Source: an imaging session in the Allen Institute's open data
# What one visual cortex neuron hears, and what it says back

A cortical neuron receives thousands of excitatory synapses and answers with occasional spikes. This session caught both sides of that exchange in one cell near the top of layer 2/3 in mouse primary visual cortex. Glutamate arriving on its dendrites was visible site by site, while calcium showed when the cell fired.

Two things stand out. First, three of the apparent inputs seem to be the neuron's own voice: they lie on one straight line and release glutamate when the cell fires. Second, the cell prefers motion one way over the reverse although its sampled inputs deliver, on average, about the same amount of glutamate for both. What differs more is how well they keep time with one another. Timing explains only part of the cell's behaviour, however.

## The cell and the experiment

The cell body lay about 113 µm below the brain surface in a four-month-old female wild-type mouse, awake on a running disc. Its depth and spiny dendrites suggest a pyramidal neuron. It carried a fast green glutamate sensor, iGluSnFR4f, and a red calcium sensor, jRGECO1a. A SLAP2 two-photon microscope scanned patches of dendrite in the plane of the cell body and in a second plane 24 µm higher.

After half a minute without gratings, the mouse spent about 21 minutes viewing full-field gratings drifting in eight directions, 50 times each. Each lasted two seconds and was followed by a one-second blank. Two stripe cycles passed any point per second. No task was recorded, nor running speed, pupil size or eye position.

Of 189 glutamate sites on labelled membrane, 128 responded repeatably to the gratings, against at most 3 of 300 dark background spots. A site is roughly a synapse, although close neighbours can blend, including synapses onto other cells. The session was dim, so this sample favours bright, active synapses. Response sizes below are percentage changes in fluorescence. They measure glutamate, not the current it produces.

The neuron produced 325 detectable calcium events, about 22 of them before the first grating. They rose together in the cell body and in the dendrites of both planes, as expected if spikes spread backwards into the tree. Each probably reflects a short burst, and single spikes were probably often missed.

## Three sites echo the neuron's own firing

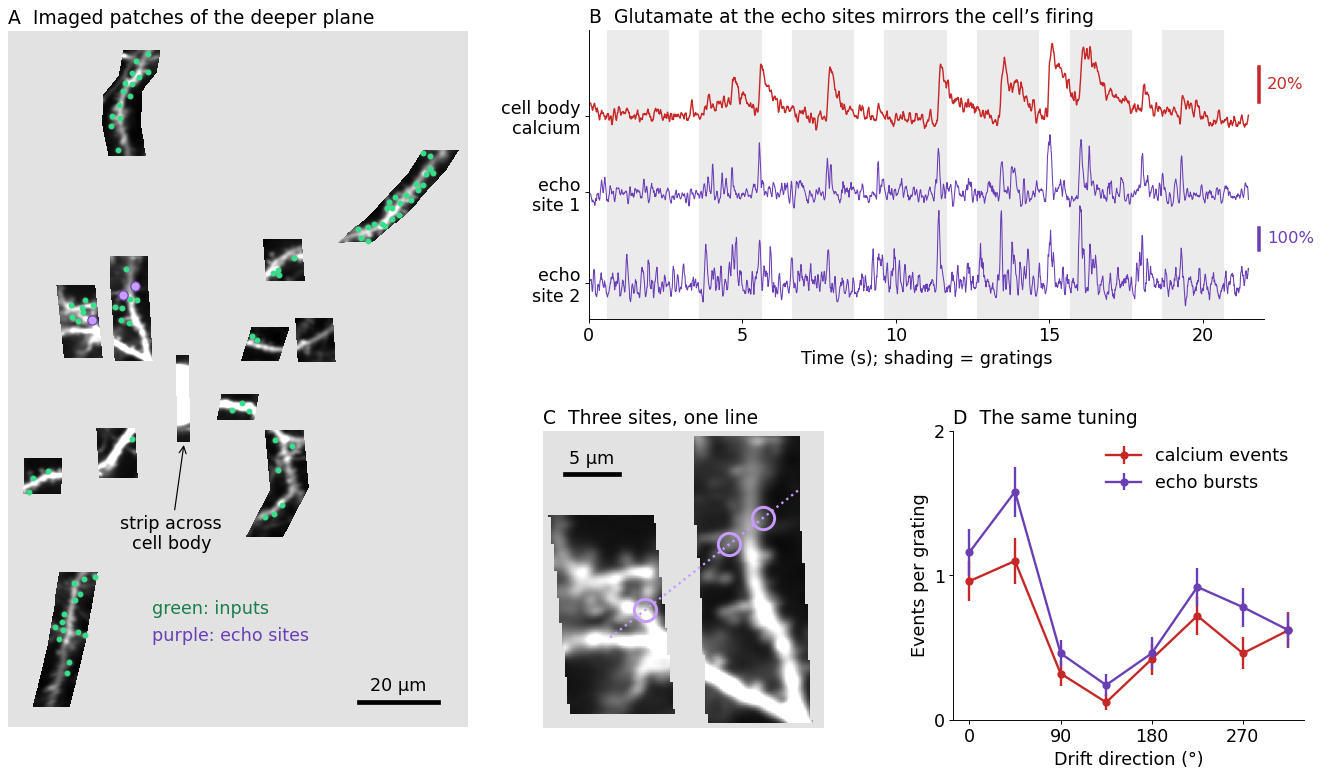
Three sites behaved unlike the rest. They gave a strong glutamate signal, within the top 5% of their range, during 81%, 62% and 35% of the cell's calcium events. The typical responsive site did so during 7%, and the next best during 18%. At the two clearest of these "echo sites", fluorescence rose by about 150% for roughly 95 ms (panel B). The echoes were already present before any grating. Larger calcium events came with larger echoes, with a rank correlation of 0.66 in the first four minutes and weaker values later.

The three were singled out by their activity alone, yet they fall on a straight line 14 µm long (panel C). The line crosses between dendritic branches about 30 µm from the cell body. Only about 5% of comparably spaced trios of sites are aligned to within a quarter of a micrometre. As their coupling implies, bursts at the two clearest sites share the cell's direction tuning, with a correlation of 0.96 (panel D). Leakage of the calcium signal into the green channel is an unlikely explanation. The echo ends while calcium is still high, and the bright cell body changed by less than 1% in green.

The simplest reading is that a branch of the neuron's own axon passes through its dendritic field, and these are three of its release sites. The same sensor is known to report a cell's spikes at its axonal boutons (Nature Methods, 2025; PMC12904790). All three lie on or beside labelled dendrite, but whether they contact the cell itself is unknown. Such self-synapses were found in only about 12% of layer 2/3 pyramidal neurons in brain slices (Nature Communications, 2018; PMC6244208). No fibre is visible along the line, and the axon of a very tightly coupled partner cell remains possible.

The echo sites are treated here as a second view of the cell's output. The other 125 responsive sites are its inputs, and their average is the "pooled input".

## Diverse inputs feed a selective cell

The neuron fired most for gratings drifting at 45° and 0°, with 55 and 48 calcium events over 50 presentations each. The reverse directions, 225° and 180°, drew 36 and 21. At 135° it gave only 6, fewer than in an equal stretch of blank screen.

Its inputs did not share one preference. At least 79 of the 125 were excited selectively by some directions. At its best direction a typical one rose by 14%, and at right angles by a fifth of that. All eight directions had supporters, with no significant excess for any. The most popular was 225°, opposite to the cell's favourite. From the pattern across inputs, the direction of a single new presentation could be identified 88% of the time. From their pooled level it could be identified 16% of the time, close to the chance level of 12.5%.

Neighbours on a dendrite were barely more alike than distant sites. The correlation between tuning curves averaged 0.02–0.05 for sites 2–10 µm apart and 0.01 for sites in different patches. Sites further apart within a patch averaged about 0.1, so some branches may have a weak bias. The correlation reached 0.2–0.4 only within 2 µm, where optical blur or spreading glutamate could explain it.

The cell therefore seems to draw on many differently tuned partners, mixed along its branches, as is usual in mouse visual cortex. Their sum keeps a mild bias that resembles the cell's tuning, with a correlation of 0.87 across the eight directions. Pooled input rose by 5.0% at 45° and 2.7% at 135°, a difference of less than twofold where the output differed five- to ninefold, depending on how faint an event is counted. A spike threshold could supply some of that sharpening.

## Inputs keep time better in the preferred direction

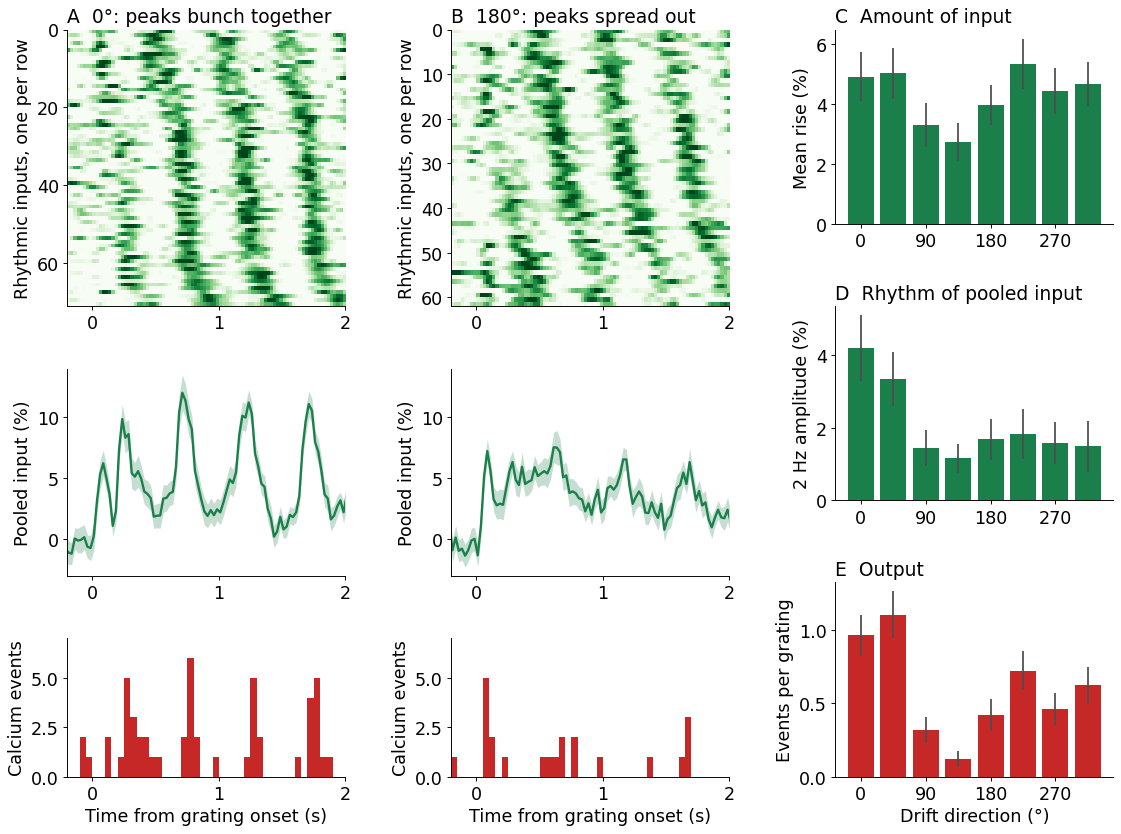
Nearly all inputs, 118 of 125, pulsed with the passing stripes in at least one direction. Each peaked at its own moment in the half-second cycle, presumably set by where its parent neuron looks in the visual field and by that neuron's delay.

At 0° many of these moments coincided, and the pooled input formed four sharp waves (panel A). At 180°, with the same stripes moving backwards, the peaks spread around the cycle and largely cancelled (panel B).

The two preferred directions drew 1.8 times as many calcium events as their opposites. They delivered only 1.07 times as much glutamate, with a 95% interval of 0.8–1.4 across sites. But the rhythm of the pooled input was 2.1 times as large, with an interval of 1.1–4.9 (panels C–E; bars show standard errors). Individual inputs pulsed only 1.2 times as strongly, so most of the gain seems to come from alignment. In the preferred directions 44% of their rhythm survived pooling, against 24% in reverse, a gap whose interval just reaches zero. Random timing would leave 11%.

At 0° the neuron followed these waves closely. Of its 48 events, 36 fell within the same 150 ms of the cycle, on average 55 ms after the input peak. The stronger rhythm was present on trials without detected firing and on the stillest half of trials. In absolute light, dark background spots carried only about 2% as much rhythm, which argues against stray light from the screen.

A possible mechanism is that inputs with offset receptive fields and different delays come into step for one direction of motion. Their coincident peaks can then cross a threshold that the same glutamate, spread over time, would not. A related model built on cat recordings obtains orientation tuning from the synchrony of thalamic inputs (Kelly and colleagues, 2014; PMC3886888). The origin of the axons seen here is unknown.

Several results limit this account. At 45°, the cell's best direction, the input was strongly rhythmic but the firing was not locked to it, whereas firing was locked at both reverse directions. At 0°, timing is not the only advantage, since about 30% more glutamate arrived than at 180°. The rhythm advantage was up to threefold in the deeper plane and only 1.3-fold in the upper one. It also fell to 1.3-fold without the five strongest inputs. Finally, the cell's overall relation between pooled input and firing predicts almost no preference for forward over reverse motion, a ratio of 1.03. Timing carries a directional signal, but a simple sum of these sites does not reproduce the output. Unequal synaptic strengths, unseen inputs or inhibition probably contribute.

## Firing follows a broad surge of glutamate

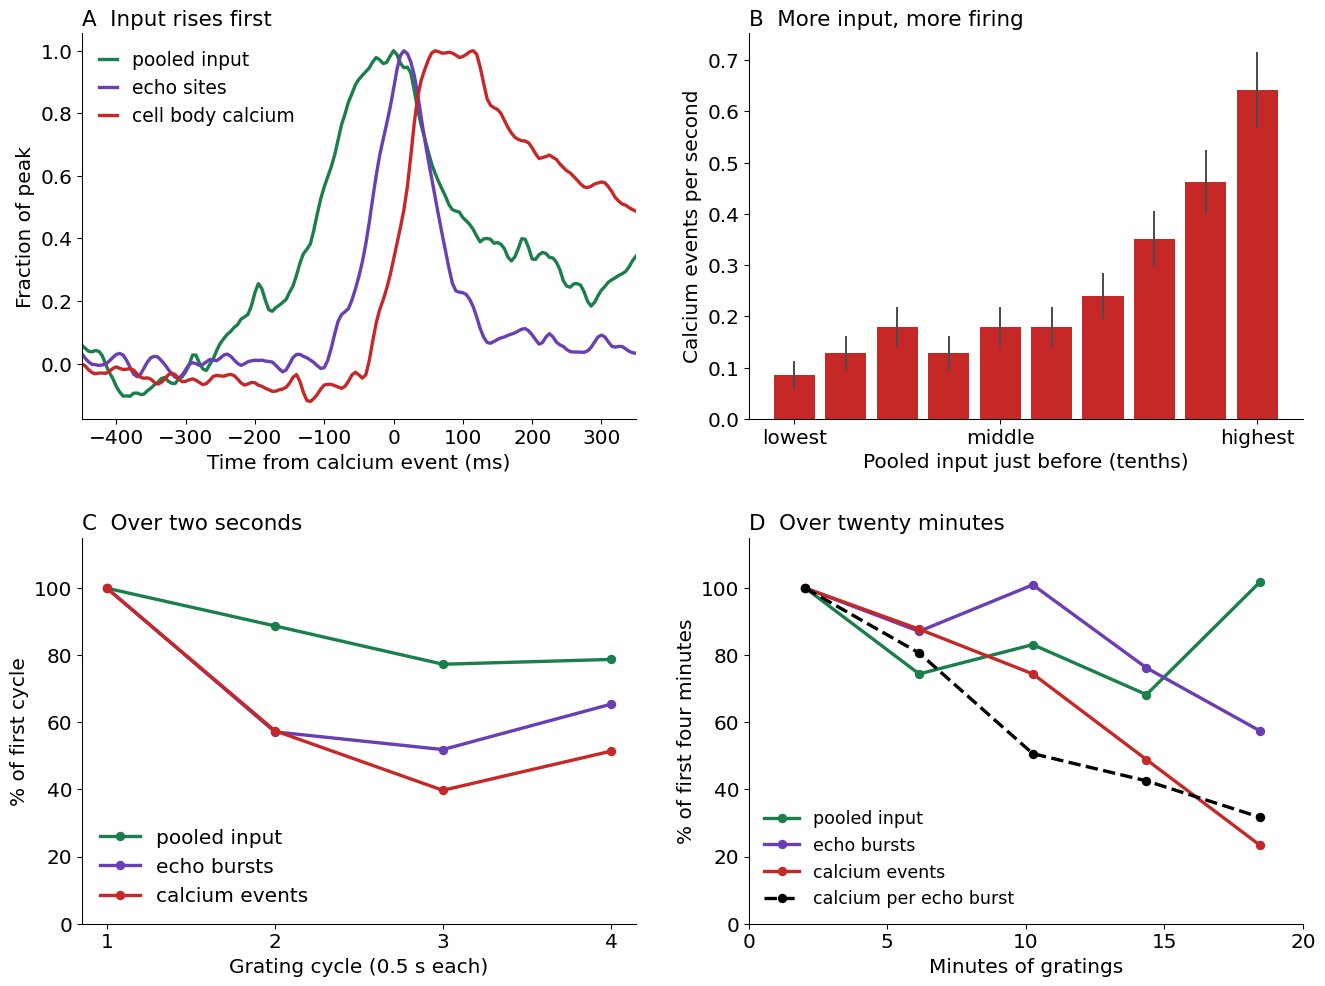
Before a calcium event, glutamate swelled on dendrites in both planes (panel A). Depending on how events are timed, the pooled input reached half its peak 55–75 ms before the echo sites did, and 90–120 ms before calcium in the cell body. Inputs and echo sites use the same sensor, so the first of these leads cannot come from a difference in sensor speed. The surge peaked at 8.7%, nearly twice the average response to a grating, and lasted about 190 ms.

Only a quarter of the rise before firing was the repeatable response to the stimulus. The rest was particular to that moment. It was widely shared: 112 of 125 inputs were above their usual level, 24 of them clearly so, and none was clearly below. Inputs tuned like the neuron took no greater part than the others (correlation −0.04). Even dark spots brightened, by about 2.5%, so the surge is probably not confined to this cell's synapses. Brain movement showed no comparable change around events.

The cell fired 0.09 events per second after the lowest tenth of input levels and 0.64 after the highest tenth (panel B). Even so, only 35% of the 410 largest surges came with a calcium event or an echo burst.

The grating thus seems to set the odds of firing, while brief swells of activity in the surrounding network help pick the moment. Those swells probably recruit inhibitory neurons too, which could explain why many fail. Inhibition is invisible to a glutamate sensor, so that remains a guess.

## The output adapts more than the input

Within a two-second grating, pooled input fell by 21% from the first cycle to the fourth (panel C above). Calcium events fell by about half, from 0.48 to 0.25 per second, and echo bursts by 35%. Nearly all of the drop in firing had happened by the second cycle, when input had lost only about a tenth. A threshold would magnify a modest loss of drive, and the cell's own adaptation or delayed inhibition could add to it.

The modest average hides opposite behaviours. Among the 79 selective inputs, 13 weakened significantly during their preferred grating and 9 strengthened. These tendencies repeated across separate sets of trials, with a correlation of 0.78. They mostly set the first half second apart: from the second cycle to the fourth, only two or three inputs changed significantly. A grating's arrival therefore recruits a different mix of synapses from its steady drift, probably because some parent neurons respond briefly and others start slowly. The direction of the preceding grating had no detectable effect on the inputs' preferred responses.

## Over twenty minutes, inputs hold while calcium fades

Across the session the inputs held up (panel D above). Their pooled response was 5.0% in the first four minutes and 5.1% in the last, with values of 3.4–4.2% between. Their tuning curves had a median correlation of 0.84 between the two halves.

Calcium events, in contrast, fell from 90 in the first four minutes to 21 in the last. That looks like strong habituation, but the echo sites suggest that much of it is a fading calcium signal. Their bursts fell only from 101 to 58, while the calcium rise accompanying a burst shrank from 15% to 5–7%. The red sensor is known to bleach (eLife, 2016; PMC4846379), and the cell body dimmed during the session.

Whether the cell also became more selective is uncertain. From the first half to the second, echo bursts went from 73 to 64 at the two preferred directions and from 119 to 55 at the other six. But this disparity came mainly from one site, whose echoes shrank by about 40%, and was not significant at the other two or in average fluorescence. Bursts during blanks did not decline, which argues against a general loss of excitability.

Body movement could be judged only from brain motion, which was greatest in the first half. Pooled responses were the same on the shakiest quarter of trials as on the rest, 4.3% against 4.4%. Eight inputs varied with motion, where about one would by chance. Small changes of focus could produce that as readily as running could.

## Three strong allies, and some contrarians

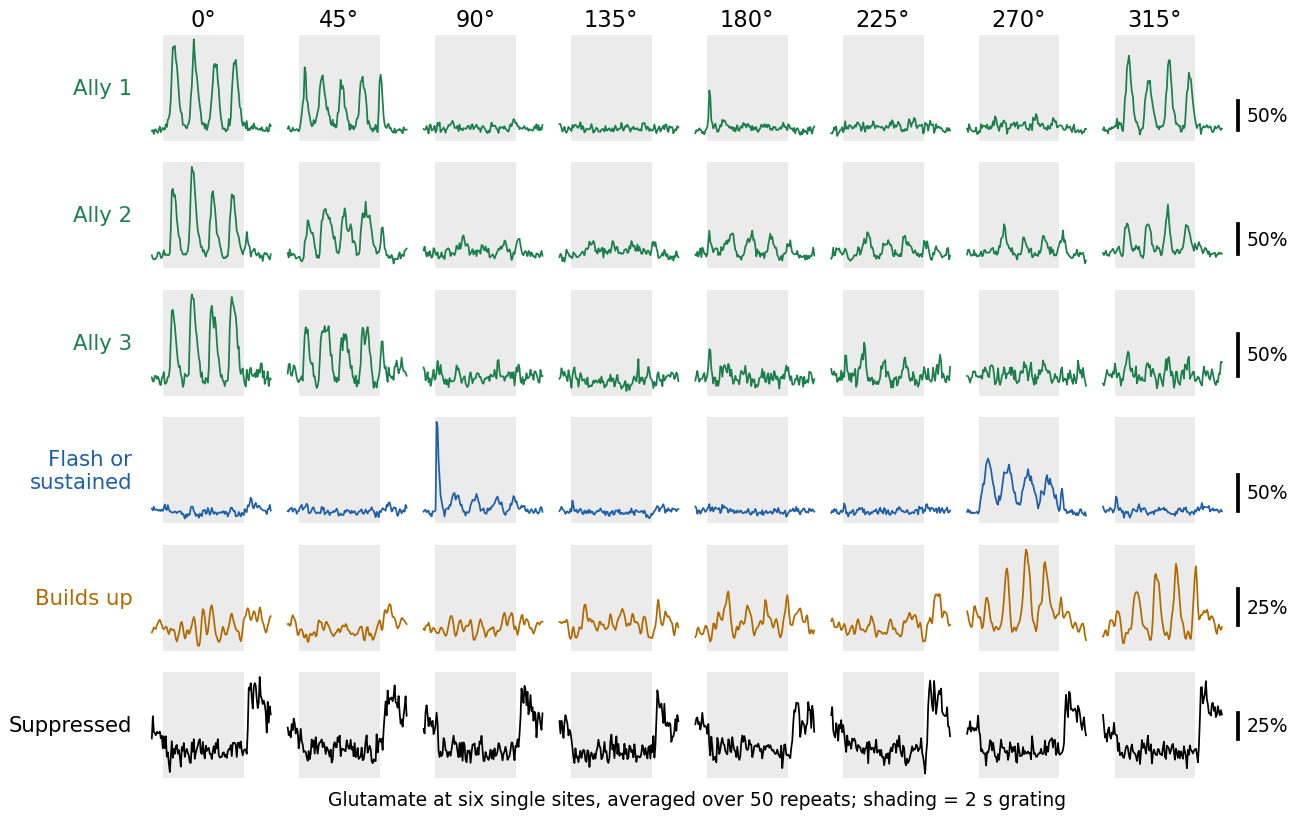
Three of the four most strongly rhythmic inputs look like members of one team (top three rows). They sit on separate branches, 73–136 µm apart. All prefer 0°, respond well at 45°, and at 0° peak within 45 ms of one another. Together they supply a quarter of the pooled rhythm in that direction. The third is also among the inputs that most consistently rise before the cell fires.

They fluctuate together beyond what the stimulus dictates. Their three pairings rank in the top ten of 7,062 pairs of inputs in different patches, with correlations of 0.16–0.27. Strong signals make correlations easier to see, and eye movements could shift all responses together, but some coupling persists during blanks, at about 0.10. They are probably not one axon: their responses at 315° differ markedly, and their coupling is looser in time than that between echo sites. A plausible guess is that they belong to a small group of similarly tuned cortical neurons that includes the recorded cell. A few such partners could bias a cell whose other inputs are mixed.

Other inputs carry quite different messages. One answers 90° with a flash of about 120% within the first tenth of a second and little afterwards. It answers the opposite direction with a slower, sustained response, so its apparent preference reverses as the grating continues (fourth row). Another builds from 4% in the first cycle to 19% in the last (fifth row).

Six to ten inputs, depending on the part of the blank compared, released less glutamate during gratings than during blanks. The clearest fell by about 25% in every direction and rebounded about 0.1 s after the stripes vanished (bottom row). Part of its apparent suppression is probably a lingering rebound, because the gap between blank and grating was about half as large after the occasional longer pause. Sixteen inputs, including this one, gave a distinct burst when the grating ended, typically peaking about 215 ms later.

Cells suppressed by contrast have long been known in the visual system. In mouse visual cortex many are inhibitory VIP interneurons (eLife, 2020; PMC7591255). The signal here is glutamate, so excitatory axons seem to carry a similar message to this neuron. They signal that a pattern has gone, alongside the many that signal what the pattern is.

## What one cell can show

These results come from one neuron in one mouse, and from a small fraction of its synapses. The firmest are the diversity of its inputs, the glutamate surge before firing and the tight coupling of the three echo sites to its output. That the echo sites belong to its own axon is a likely interpretation. That input timing helps create its direction preference is a hypothesis, supported at 0° and incomplete at 45°. Tracing the axon and recording the cell's voltage during the same gratings would test both.

